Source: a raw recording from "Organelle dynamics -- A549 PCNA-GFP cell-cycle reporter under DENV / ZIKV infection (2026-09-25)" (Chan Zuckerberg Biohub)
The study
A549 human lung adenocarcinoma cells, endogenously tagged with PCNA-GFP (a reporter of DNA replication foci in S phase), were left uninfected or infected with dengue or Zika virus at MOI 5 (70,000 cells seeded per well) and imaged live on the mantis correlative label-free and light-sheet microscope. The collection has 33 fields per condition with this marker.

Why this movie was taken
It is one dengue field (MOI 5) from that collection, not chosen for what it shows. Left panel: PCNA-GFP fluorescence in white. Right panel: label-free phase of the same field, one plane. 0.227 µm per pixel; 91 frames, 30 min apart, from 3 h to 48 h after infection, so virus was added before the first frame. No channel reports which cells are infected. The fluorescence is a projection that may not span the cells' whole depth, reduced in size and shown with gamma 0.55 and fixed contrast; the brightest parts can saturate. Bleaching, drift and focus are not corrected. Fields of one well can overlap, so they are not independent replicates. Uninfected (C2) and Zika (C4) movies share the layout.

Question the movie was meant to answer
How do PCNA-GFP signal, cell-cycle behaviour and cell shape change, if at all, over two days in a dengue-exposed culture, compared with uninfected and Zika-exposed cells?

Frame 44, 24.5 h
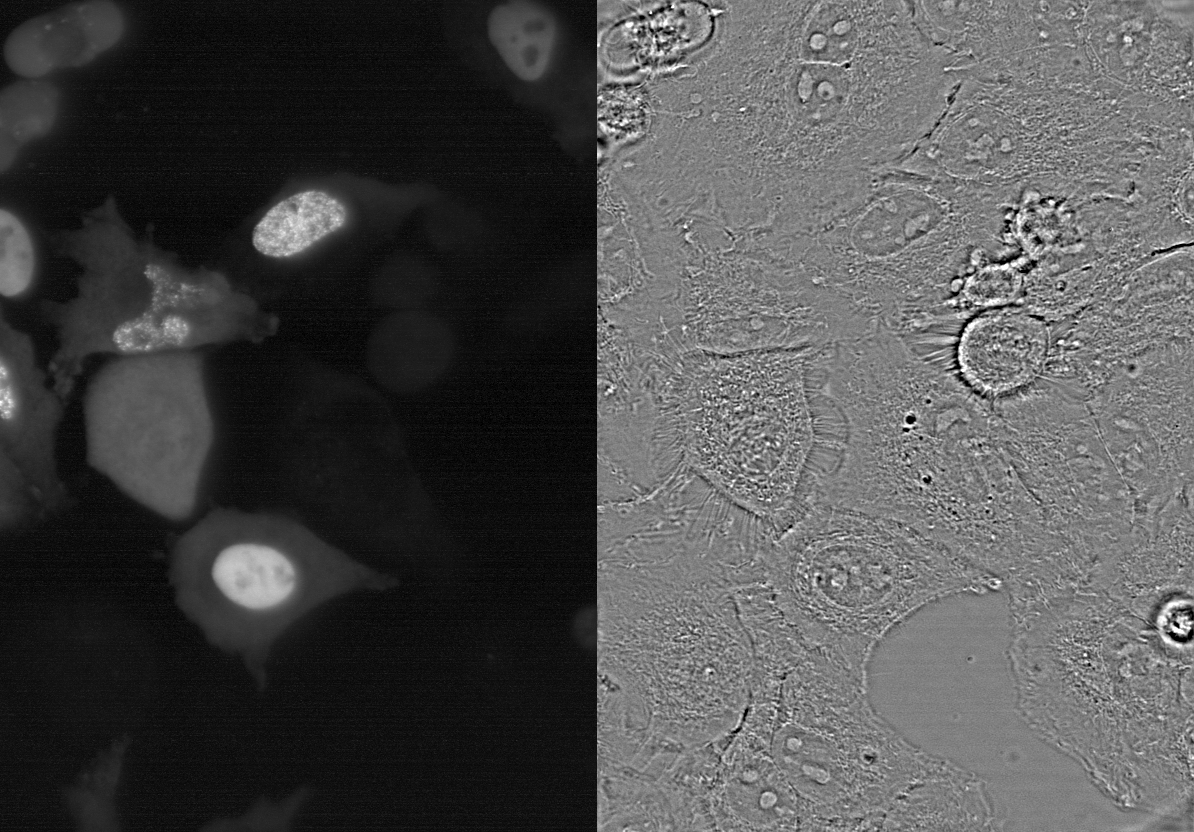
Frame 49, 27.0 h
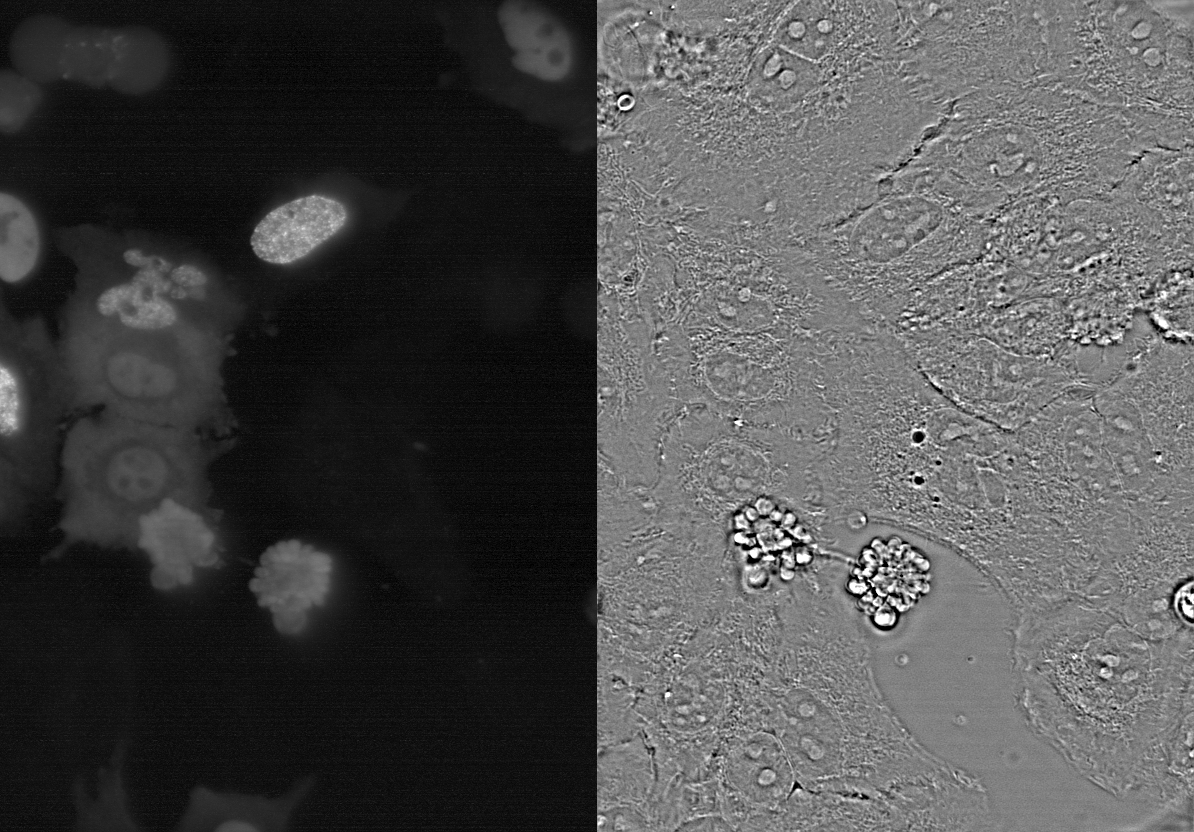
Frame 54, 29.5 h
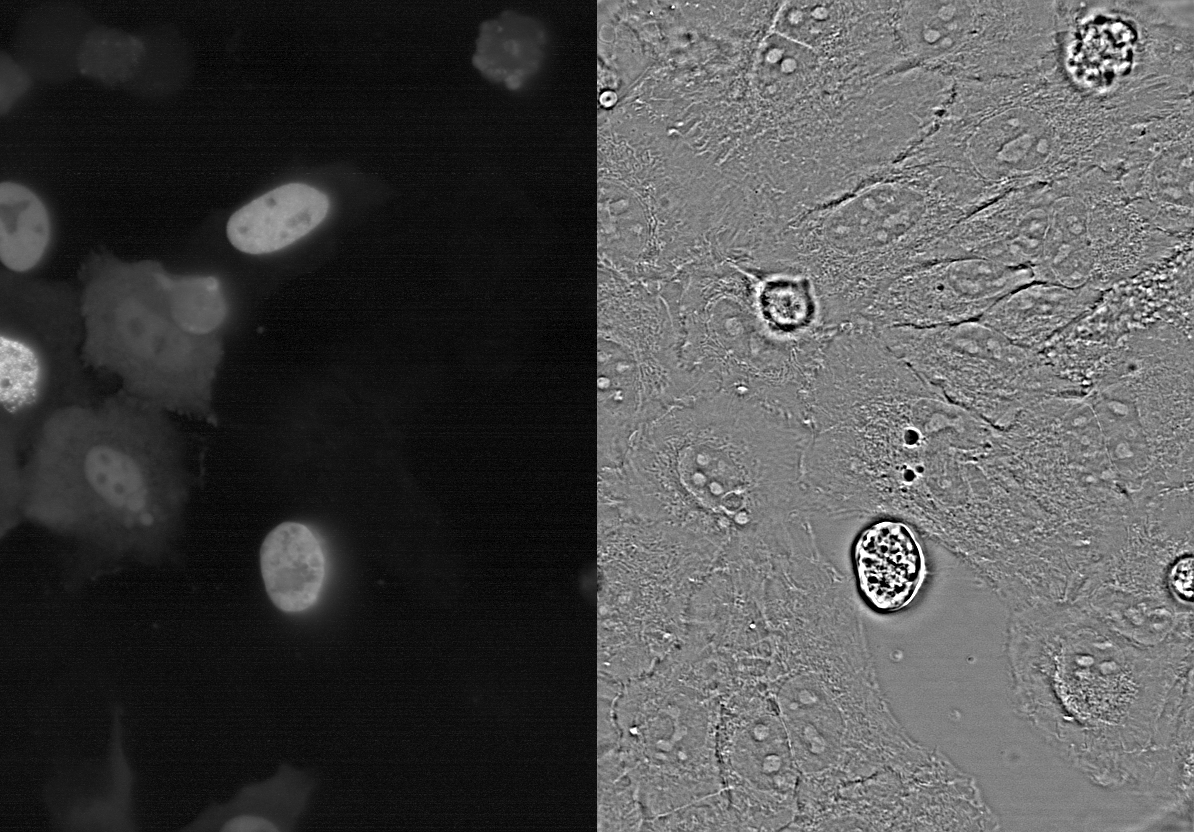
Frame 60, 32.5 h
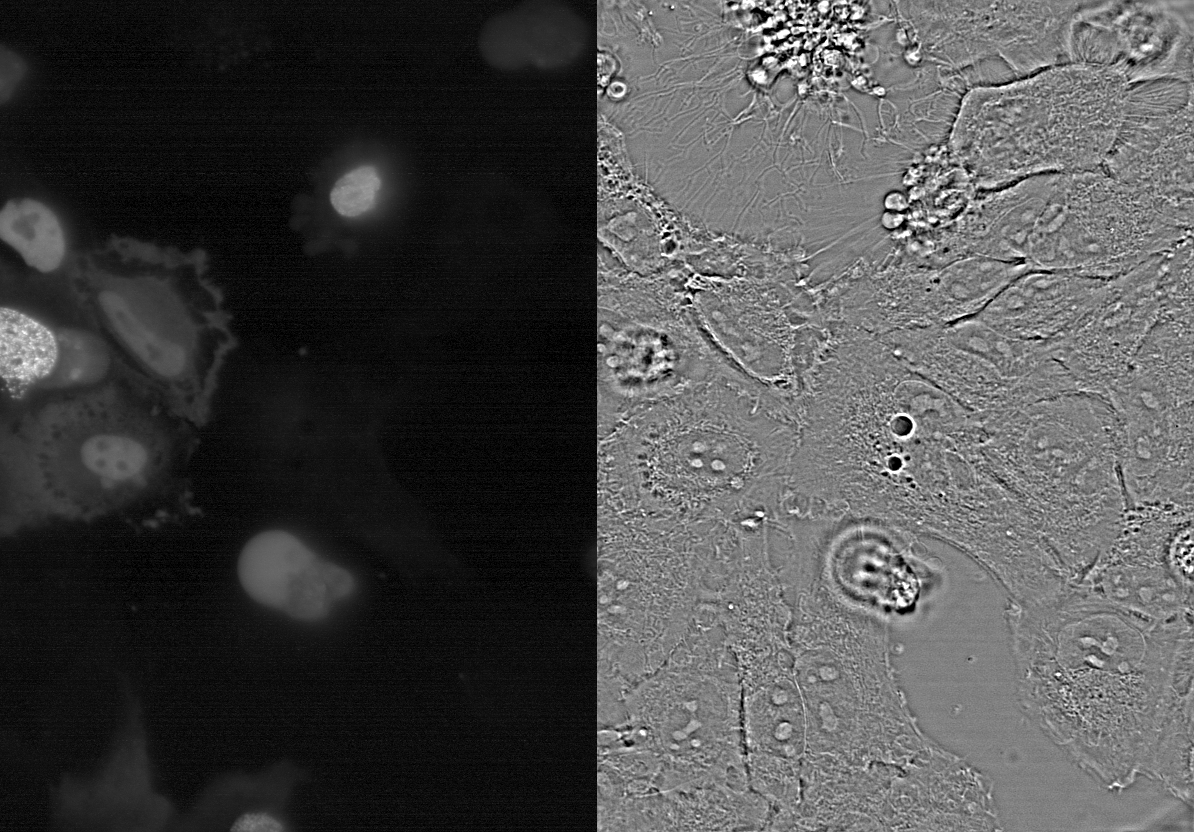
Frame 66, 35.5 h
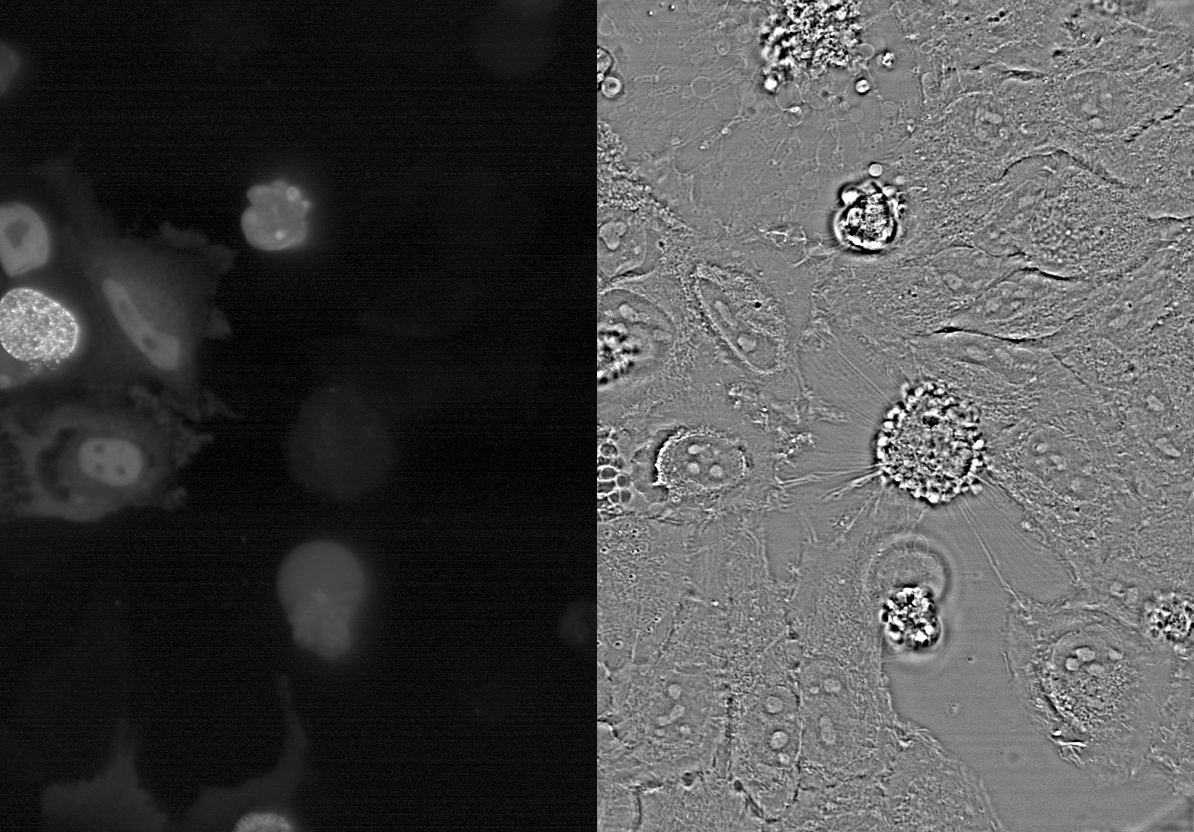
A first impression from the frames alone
PCNA foci are lost, restored without mitosis, then lost again. Seen: foci from 24.0 h fade by 39.0 h and PCNA is even with sharp nucleoli at 40.0 h. Foci fill the same nucleus by 41.5 h, coarsen, then largely disperse by 46.5 h. No rounding or division intervenes. Inference: a second S phase after a skipped mitosis, a reversible checkpoint pause, or PCNA loading for repair. The sharp focus during the even period argues against defocus. A similar uninfected case was noted, so this is not specific to dengue.

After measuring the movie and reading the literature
DNA copying appears to pause, then resume
In one cell of a dengue-exposed culture, the bright spots marking DNA copying vanished for about two hours and came back looking mid-to-late rather than early in the process, which suggests one interrupted round of copying rather than a second one; the cell died soon afterwards.

Untested: no channel reports DNA synthesis, DNA content, damage or infection. What follows about forks and causes is inference from one nucleus.

The observation is real. PCNA foci disappear between 38.5 and 39.0 h, the nucleus stays evenly bright with crisp nucleoli to 40.5 h, and foci fill it again by 41.5 h. They coarsen until 46.0 h, mostly disperse at 46.5 h, and the cell collapses at 47.0 h. The foci index falls from 0.43 to 0.11 and climbs to 0.52. Size, PCNA level and outline are continuous, so no division or cell swap occurred. Another nucleus keeps its foci through the gap. The projection may miss some depth, but foci leaving it while nucleoli stay sharp is unlikely.

The first reader offered a second S phase, a pause, or repair. A new S phase should open with the early pattern; a resumed one should continue where it stopped. I trained a reader of S progress on ten complete S phases (r = 0.92 on left-out cells). In 29 of 29 other foci onsets, the first ten frames had median readings of 0.14-0.34. The target's return had a median of 0.70, with all ten frames at 0.55 or above, after 0.6-0.75 before the loss; training on uninfected cells alone gave the same.

The "similar uninfected case" is instructive. A giant nucleus in field_C_2_0168 lost foci, waited 7.5 h and restarted without mitosis. It restarted with the early pattern. So the two look alike in outline but are probably different events.

I favour one S phase paused about two hours and resumed (about 65%). Against it: the first foci period already lasted about 15 h, as long as many whole S phases; matching foci positions across the gap was inconclusive; and the reader cannot recognise repair foci. Repair or pre-death loading (about 20%) and partial re-replication (about 12%) remain. Shrinkage of the nucleus does not discriminate.

A wider pattern deserves counting: 5 of 5 losses from 22.5 h on in the two dengue fields lacked the strongest late-S contrast (0.28-0.45), against 0 of 6 time-matched uninfected losses (0.47-0.76), though the target sits at the boundary and an earlier uninfected giant nucleus read 0.27. This is one well per condition, with infection unmarked.

Reversible PCNA loss and recovery is known under hydroxyurea (PMC11765805). What is left as new is a candidate event without added replication drug, in a dengue-exposed culture. I found no report of it; the record has no paper.

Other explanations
1. PCNA loaded for repair or before death in a G2 cell: about 20%. For: about 15 h of foci beforehand, death within 1 h of the second loss. Against: foci fill the nucleus and follow mid-to-late S progression for 5 h, but the reader was not trained on repair foci. Needs EdU with gamma-H2AX/RPA; cannot be run here.
2. Second S phase or re-replication after a skipped mitosis: about 12%. For: no division; about 15 h of earlier foci. Against: no early-S pattern on return, unlike 29 of 29 other onsets including the true uninfected re-entry. Partial re-replication of late regions is not excluded; needs DNA content and EdU.
3. Artefact (projection depth, defocus, cell swap): about 3%. Against: sharp nucleoli, continuous track, another nucleus with foci in the same frames.
4. Missed mitosis: well under 1%; size, level and outline are continuous at each 30 min step.

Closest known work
Nearest, PMC11765805 (passages read): PCNA foci dissolve on hydroxyurea (half-time 2 min) and re-form within minutes during recovery in the same cell; with the checkpoint intact, cells complete S and divide. Same: reversible loss of S-phase PCNA foci in one cell. Left as new here: a candidate event without added replication drug, in a dengue-exposed culture, with a 2 h gap and later death. No RPA or synthesis measurement here.
PMC10653888 (passages read): in A549, dengue 4 activates the integrated stress response, peaking at 24 h, with PKR-dependent translation arrest. Only a possible upstream cause; the passages read do not address PCNA or S phase, and the serotype used here is not stated.
PMC7619400 (abstract opening only): without the replication checkpoint, PCNA/RFC are depleted and forks fail to restart.
PMC7473519, PMC8155957 (abstract openings only): barriers to re-replication, relevant to rival 2.
PMC9093132 (abstract opening only): Zika, DNA damage and mitotic catastrophe in neural progenitors.

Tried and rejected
First segmentation run left no output and was replaced; first staging model failed on missing values, rerun in checks. Apparent return of foci in field_C_3_0336 near (240,480), frame 45, was a bright corpse over the nucleus; a late rise in another nucleus there, frames 88-91, was a track passing to dying, fragmented material. Apparent re-entry in field_C_2_0115 was a normal mitosis at about frames 44-46 followed by G1 and S; a second candidate there showed the halving expected of mitosis. Foci-position matching was inconclusive. One automated loss in the main movie (frame 72) is a dying cell and was not counted. Nuclear shrinkage was withdrawn as evidence against a second S.

